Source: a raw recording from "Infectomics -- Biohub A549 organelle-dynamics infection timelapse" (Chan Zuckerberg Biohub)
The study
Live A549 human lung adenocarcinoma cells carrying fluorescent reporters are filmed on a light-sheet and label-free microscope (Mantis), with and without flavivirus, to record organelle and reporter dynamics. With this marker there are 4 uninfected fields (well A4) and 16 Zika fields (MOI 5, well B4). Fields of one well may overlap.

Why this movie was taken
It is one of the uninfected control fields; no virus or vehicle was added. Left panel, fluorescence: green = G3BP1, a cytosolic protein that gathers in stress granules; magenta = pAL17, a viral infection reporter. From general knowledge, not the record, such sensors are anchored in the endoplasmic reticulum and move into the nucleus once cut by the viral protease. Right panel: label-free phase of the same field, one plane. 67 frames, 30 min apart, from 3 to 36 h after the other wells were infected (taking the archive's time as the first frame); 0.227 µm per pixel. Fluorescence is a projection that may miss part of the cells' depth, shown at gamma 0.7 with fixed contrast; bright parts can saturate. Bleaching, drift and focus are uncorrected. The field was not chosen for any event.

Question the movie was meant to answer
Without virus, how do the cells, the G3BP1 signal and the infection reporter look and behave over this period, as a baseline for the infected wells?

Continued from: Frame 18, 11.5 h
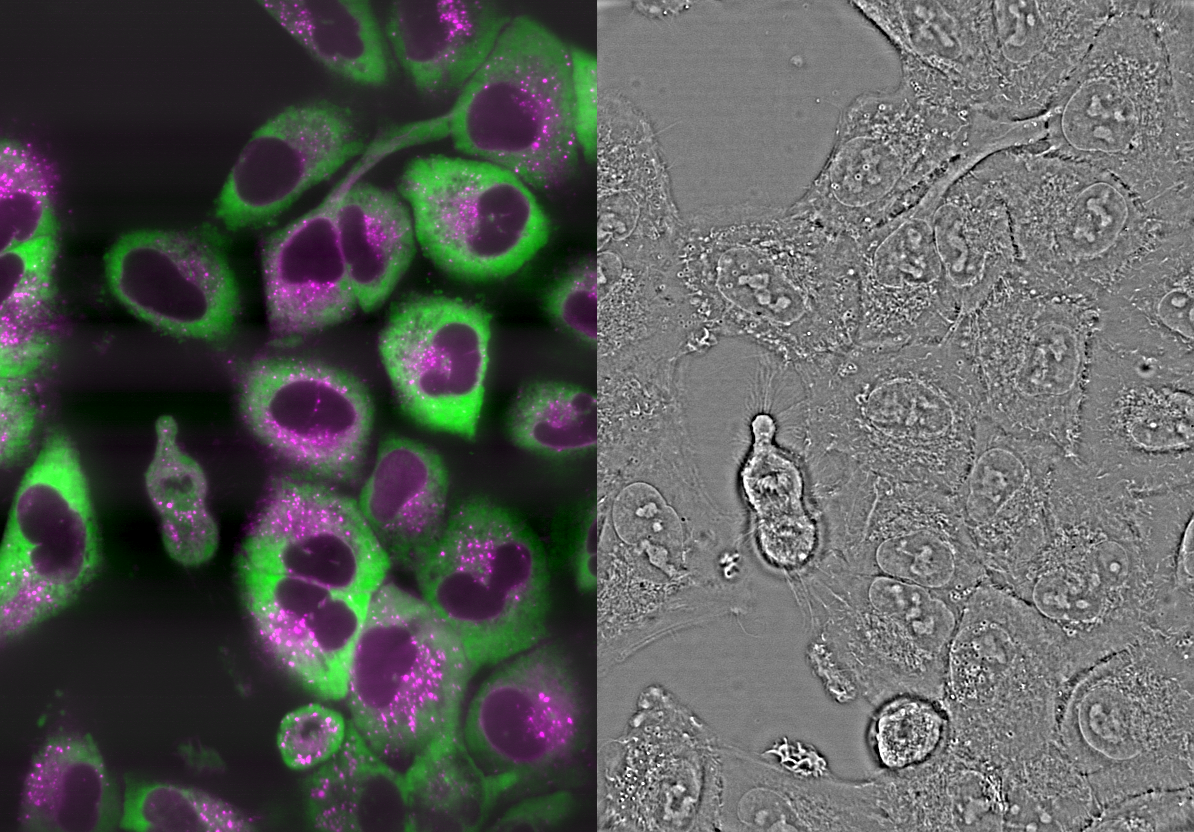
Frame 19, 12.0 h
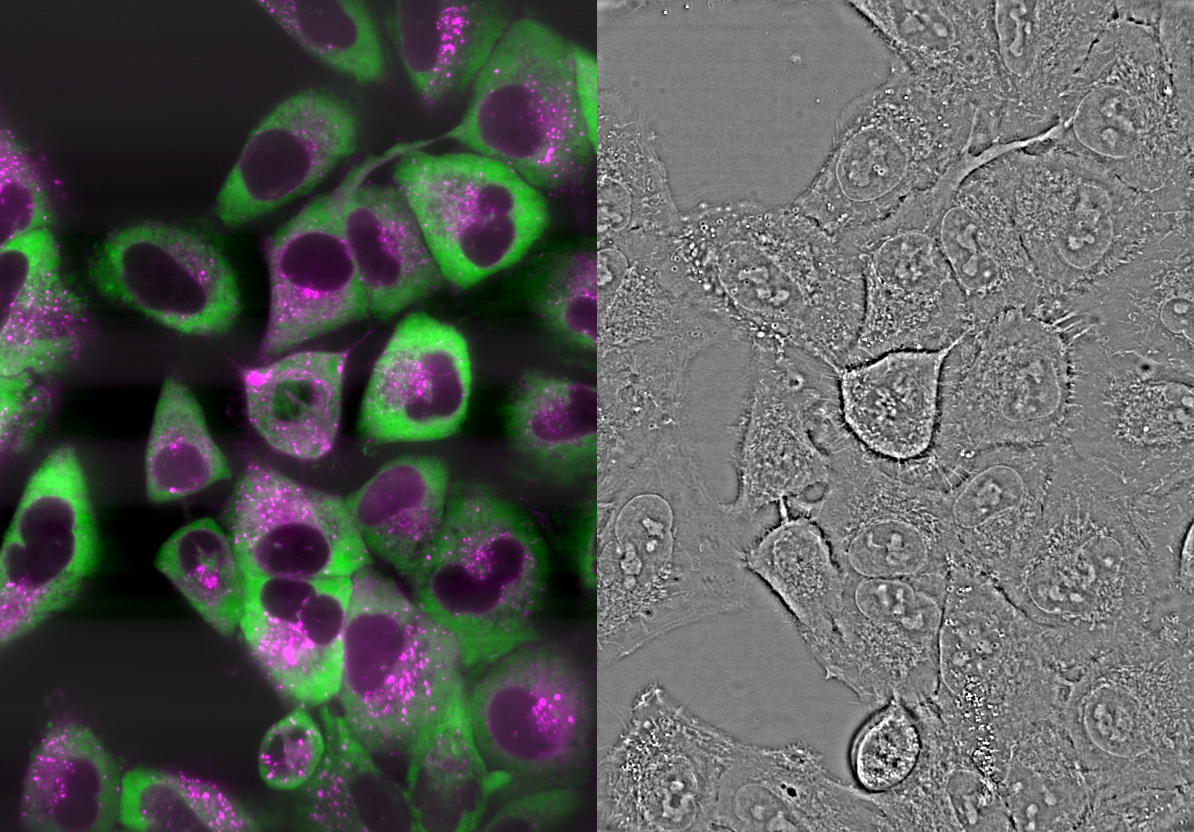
The spindle-shaped cell left of the trio has divided, so its waist was a cleavage furrow. Both daughters have already spread into polarised shapes with G3BP1-free nuclei, so nuclear rebuilding, exclusion of G3BP1 and re-adhesion all came within about half an hour. Export may not be needed for this: in other human cells, chromosome clustering keeps large cytosolic assemblies out before the envelope seals (PMC8786303). A short strand in phase still joins the daughters, probably the intercellular bridge. The upper daughter's nucleus carries more pAL17 haze than its sister's, again without virus; newly rebuilt nuclei may be a recurring source of this background.

Its right-hand neighbour, spread with an oval nucleus at 11.5 h, has contracted onto retraction fibres. G3BP1 now enters its blurred nuclear region, while pAL17 forms curved, sheet-like membranes around it and a dense patch at one corner. This fits nuclear envelope breakdown with ER pushed outward, and supports at least some reporter being in ER or envelope membranes.

The round cell below remains undivided after 3 h but has grown a pointed end, so partial re-spreading is now possible. Stress granules remain absent.

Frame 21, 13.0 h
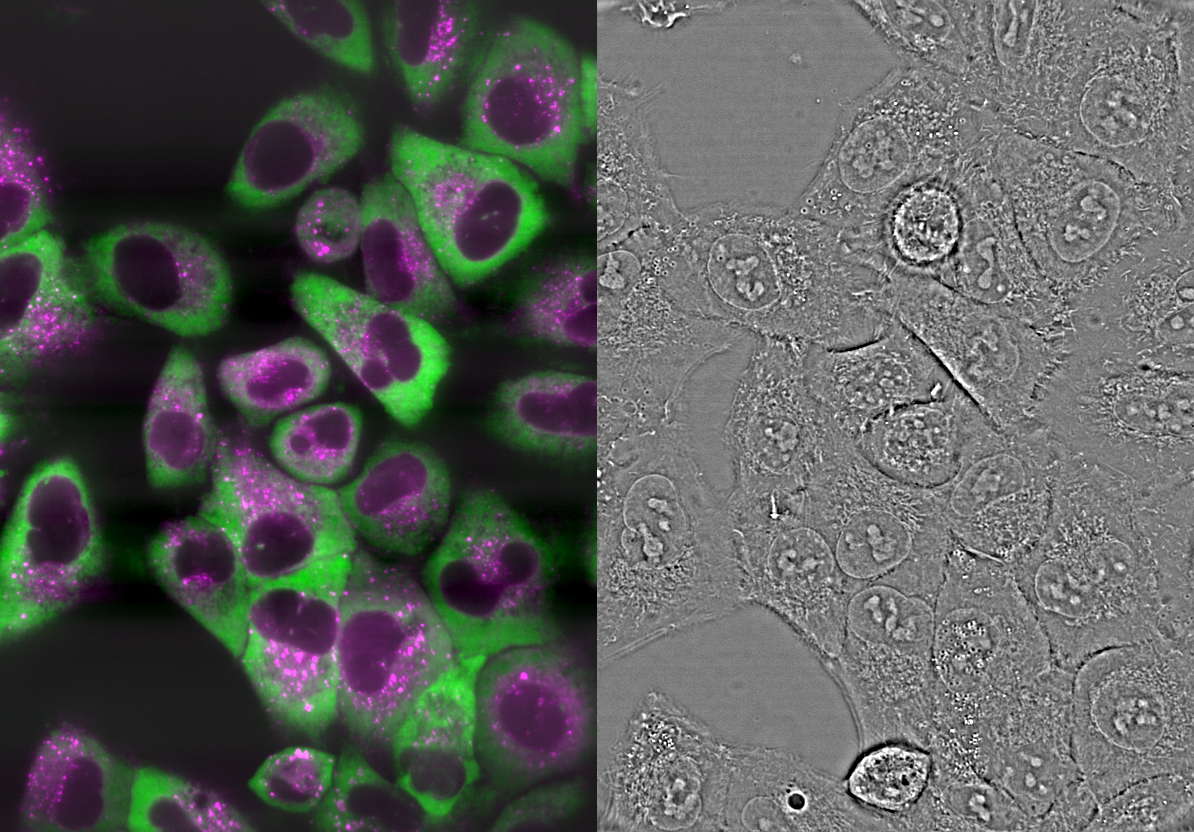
The cell contracted onto retraction fibres at 12.0 h was in mitosis. By 12.5 h it is two daughters, and by 13.0 h G3BP1 is excluded from their nuclei. The dense corner patch of pAL17 goes mainly to the upper daughter and has dispersed by 13.0 h, so membrane cargo can be shared unequally, making sisters differ without virus. The lower daughter has a small round G3BP1-free body beside its nucleus: a nuclear lobe, vacuole or micronucleus from a missegregated chromosome.

The cell above them is probably entering mitosis. Its pAL17 collects in a nuclear indentation at 12.5 h, fitting convergence on the centrosome, and by 13.0 h it is a sphere with no clear nucleus. The bright cell alongside elongates into the space vacated by the divided neighbour.

The round cell below the trio became spherical again at 12.5 h, then lens-shaped, so its re-spreading is unstable; it remains undivided after 4 h. No convincing stress granules or pAL17-filled nuclei appear.

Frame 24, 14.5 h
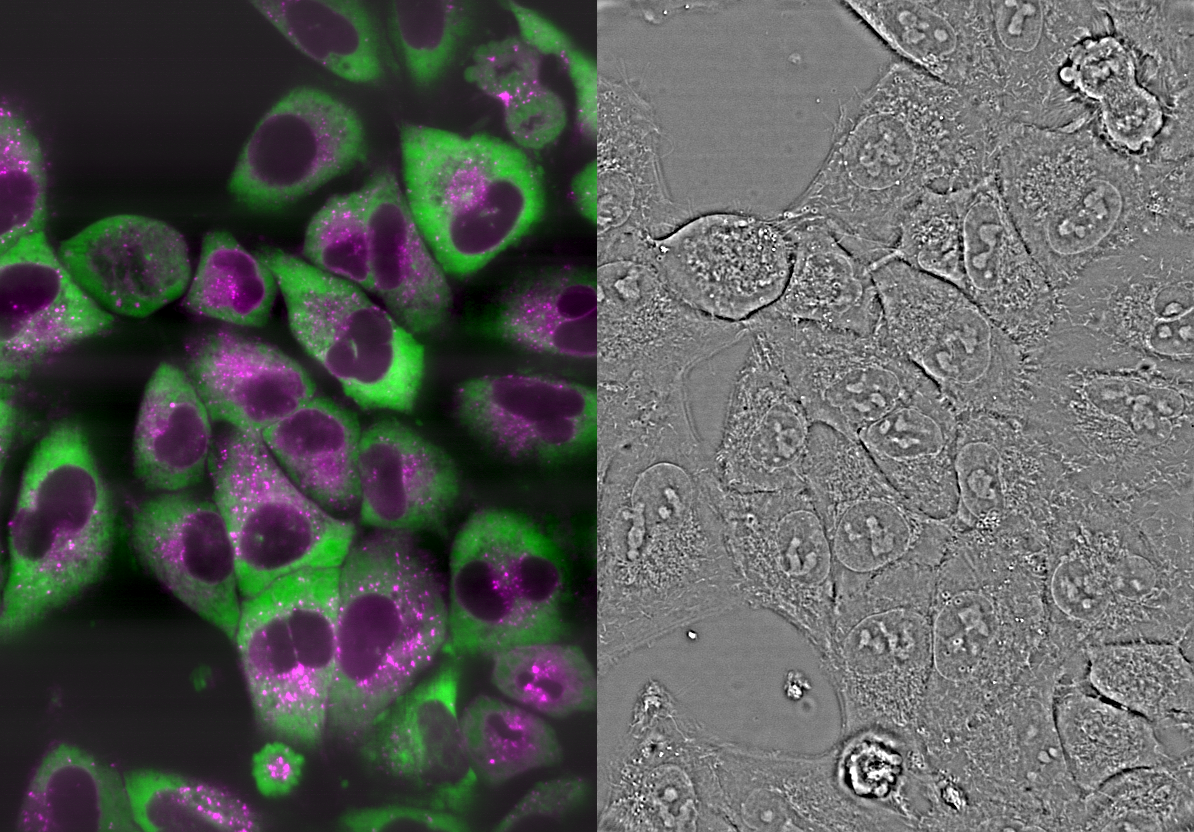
Division dominates this interval, while one cell is probably dying. The sphere seen at 13.0 h splits by 13.5 h, and its daughters regain G3BP1-free nuclei by 14.0 h. The large cell at lower right follows: at 14.0 h a G3BP1-poor central band, probably the metaphase plate, replaces its nucleus, and two daughters lie there by 14.5 h. The upper-right cell goes from interphase at 13.5 h to a blebbing dumbbell at 14.5 h, fitting cytokinesis, with pAL17 dense near the waist. The oval cell on the left rounds as G3BP1 enters its nuclear region, probably starting mitosis.

The round cell below the trio never divided. It abruptly shrinks and blebs, with pAL17 collapsed centrally and fragments nearby, suggesting apoptosis after failed mitosis or earlier damage. Its G3BP1-rich blebs are not stress granules.

The suspected micronucleus becomes a lobe, then part of one nuclear outline, favouring a folded nucleus. No surviving interphase nucleus shows convincing pAL17 filling.

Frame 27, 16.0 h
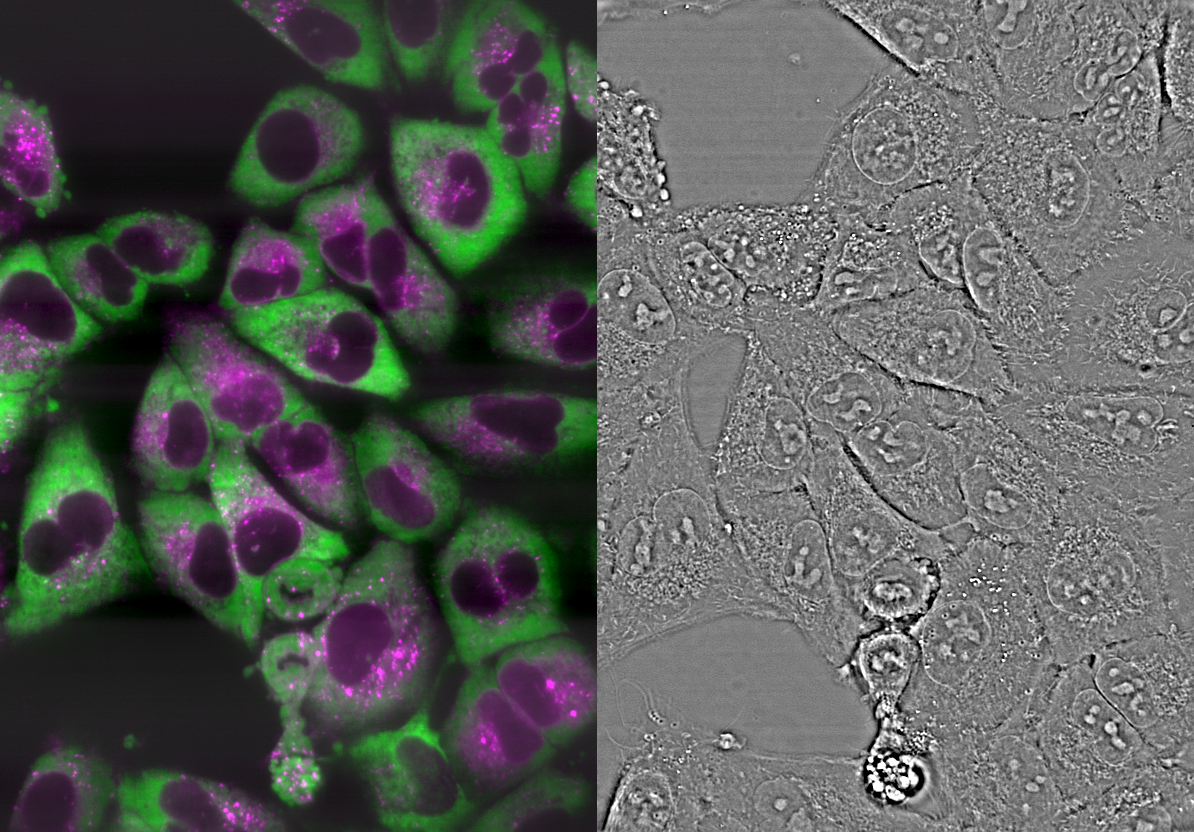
Division continues through the sheet. The oval cell on the left was in mitosis as suspected: at 15.0 h it blebs around separating G3BP1-poor chromosome masses, and by 15.5 h two daughters have rebuilt G3BP1-free nuclei. The upper-right dumbbell has also become two interphase cells. At 15.0 h their nuclei already exclude G3BP1 within fairly simple outlines; by 15.5–16.0 h both are strongly lobed around their pAL17 clusters. Lobing here follows envelope rebuilding, so cytoskeletal folding is more likely than uneven reassembly; micronuclei remain possible.

The cell above the dying one divides without fully rounding. Still in interphase at 15.0 h, it contracts by 15.5 h around an irregular chromosome region, and by 16.0 h two daughters hold G3BP1-poor arcs or rings, fitting telophase. A G3BP1-containing stalk joins the lower daughter to the corpse, perhaps through retained adhesion or early engulfment.

The corpse becomes a cluster of phase-dense bodies, supporting apoptosis. The left-edge cell rounds at 15.0 h and then blebs, probably dividing partly out of view, though its marginal G3BP1 dots are not stress granules. The lower-right daughters' enlarging nuclei carry pAL17 haze, again without virus.

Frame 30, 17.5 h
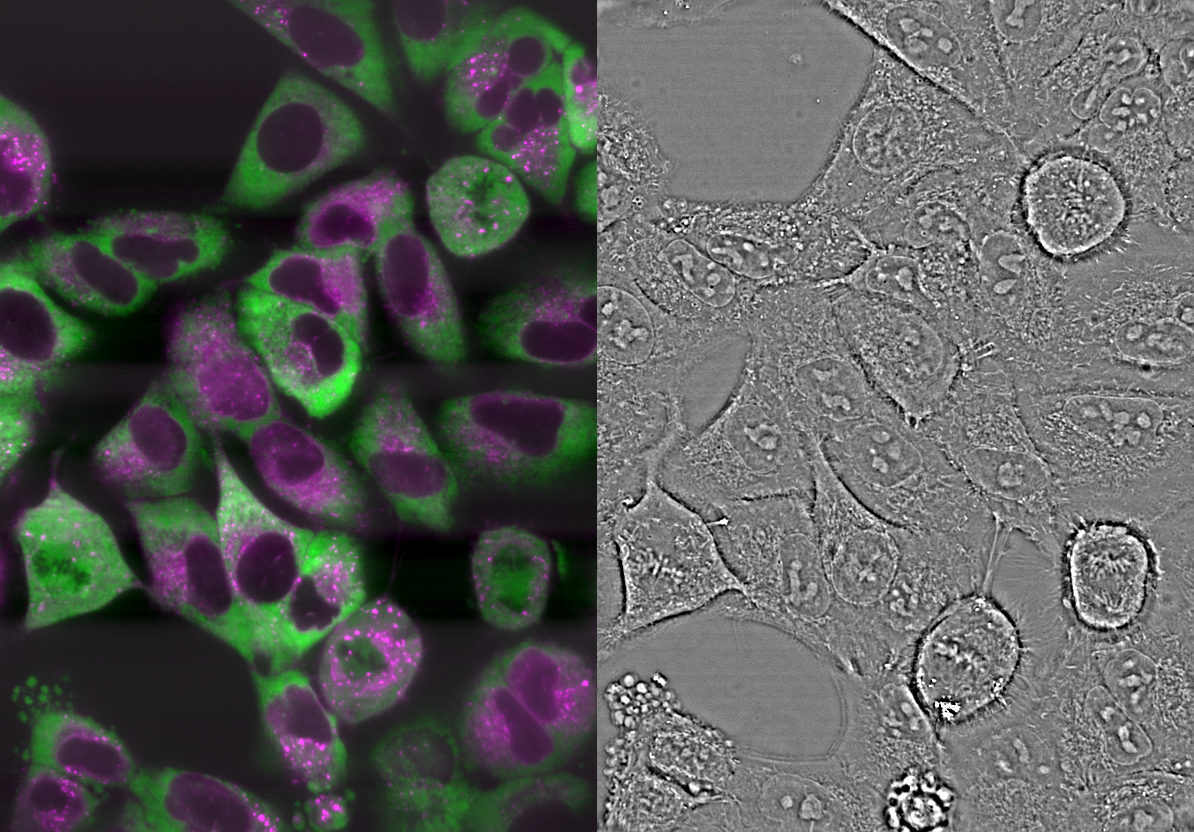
The sheet is at a peak of division: four cells with intact nuclei at 17.0 h are in mitosis by 17.5 h. In three, G3BP1 has entered the former nuclear region except around irregular or band-like G3BP1-poor chromosome masses, and phase suggests plates in some. The right-hand cell is ahead: phase shows two fan-like masses at opposite ends with G3BP1 between them, fitting anaphase within half an hour of an intact nucleus. The large left-hand cell is still polygonal and attached, so envelope breakdown again precedes full rounding. Two of the others had pAL17 gathered at the nuclear indentation or centre beforehand, fitting centrosomal convergence. This clustering could be chance among cycling cells; whether the other three divide on time remains open.

The bottom-left cell completes the sequence: a sphere at 16.5 h, a blebbing pair at 17.0 h and two nucleated daughters at 17.5 h, beside G3BP1-filled blebs that could mimic granules.

The daughters above the corpse had smooth G3BP1-free nuclei at 16.5 h, and both became lobed by 17.0–17.5 h, again after envelope rebuilding. The corpse remains distinct, giving no support for engulfment. Stress granules and convincing nuclear pAL17 filling remain absent.

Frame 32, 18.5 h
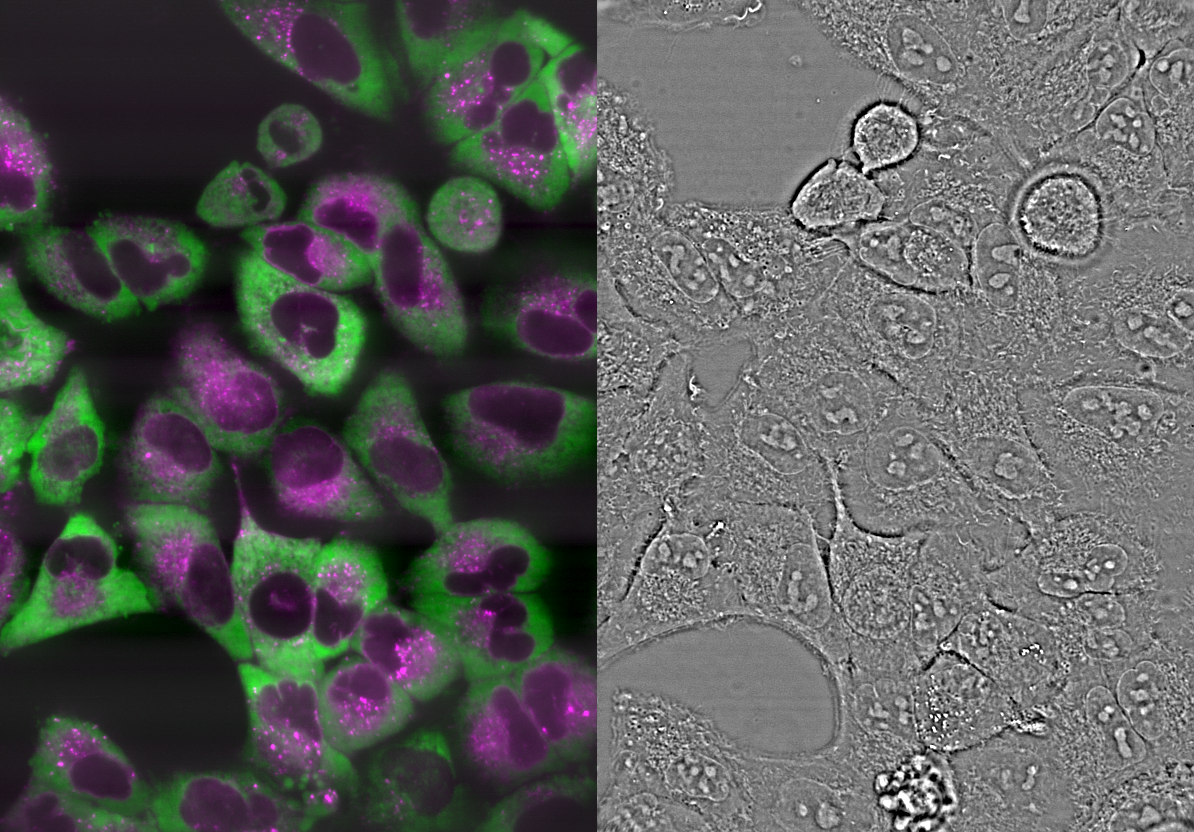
The division peak resolves mostly on time. Three of the four mitotic cells have split by 18.0 h; the upper-right sphere remains single at 18.5 h, shrunken and without a clear G3BP1-free nucleus, so its delay could be slow alignment or early damage. The oval-nucleated cell beside the upper gap overtakes it, with a G3BP1-poor plate at 18.0 h and two telophase-like daughters by 18.5 h.

The polygonal cell's daughters show G3BP1-poor rings at 18.0 h, fitting chromosomes curved around trapped cytoplasm. By 18.5 h the lower one has cleared G3BP1 from its nucleus, while its sister retains some, probably through slower clearance or overlying cytoplasm. The right-hand pair already had G3BP1-free, two-lobed nuclei at 18.0 h, and these lobes deepen by 18.5 h around each pAL17 cluster. Lobes may therefore begin as envelopes close around curved chromosomes, but they go on developing afterwards, perhaps through pulling on the nucleus near the centrosome.

The cell at the left edge is probably entering mitosis, as G3BP1 invades its nuclear region. The hazy central nucleus becomes dimmer in pAL17, favouring overlying membrane over cleavage. Stress granules remain absent.

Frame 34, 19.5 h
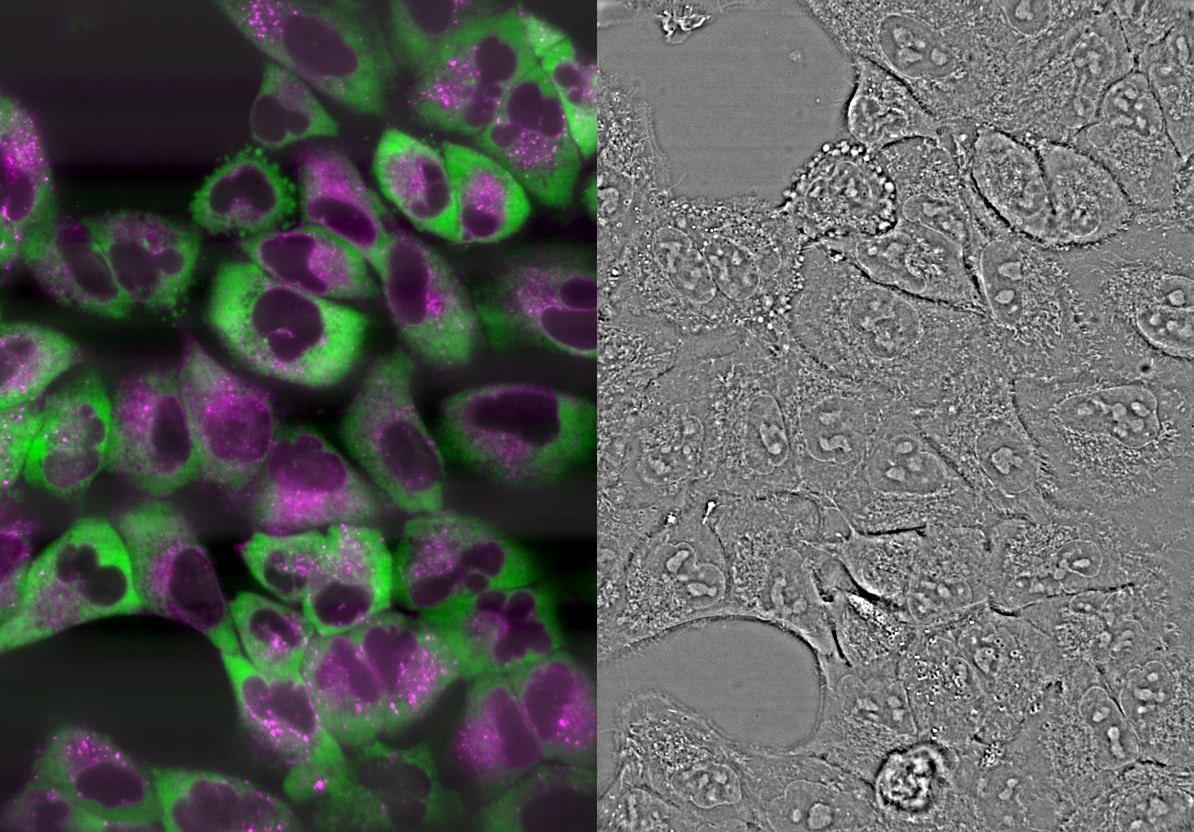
The delayed upper-right sphere was slow rather than failing: at 19.0 h it splits, apparently unequally, and by 19.5 h two similar daughters have G3BP1-free nuclei. The cell that trailed a thread toward the centre is faster. It is in interphase at 18.5 h, shows a G3BP1-poor chromosome region among scattered pAL17 puncta at 19.0 h, and forms two nucleated daughters by 19.5 h. The left-edge cell rounds at 19.0 h and is flattened and nucleated again by 19.5 h, having probably divided partly out of view.

Of the sisters beside the upper gap, one spreads smoothly while the other grows many G3BP1-filled marginal blebs, probably from cortical contraction outpacing re-adhesion; these are not stress granules.

The polygonal cell's slower daughter becomes multilobed, but so does the oval nucleus at the sheet's centre without dividing, so lobing need not follow mitosis. Its upper neighbour keeps pAL17 haze with overlying puncta, which still favours membrane signal over cleavage. The corpse compacts into a rounder body.

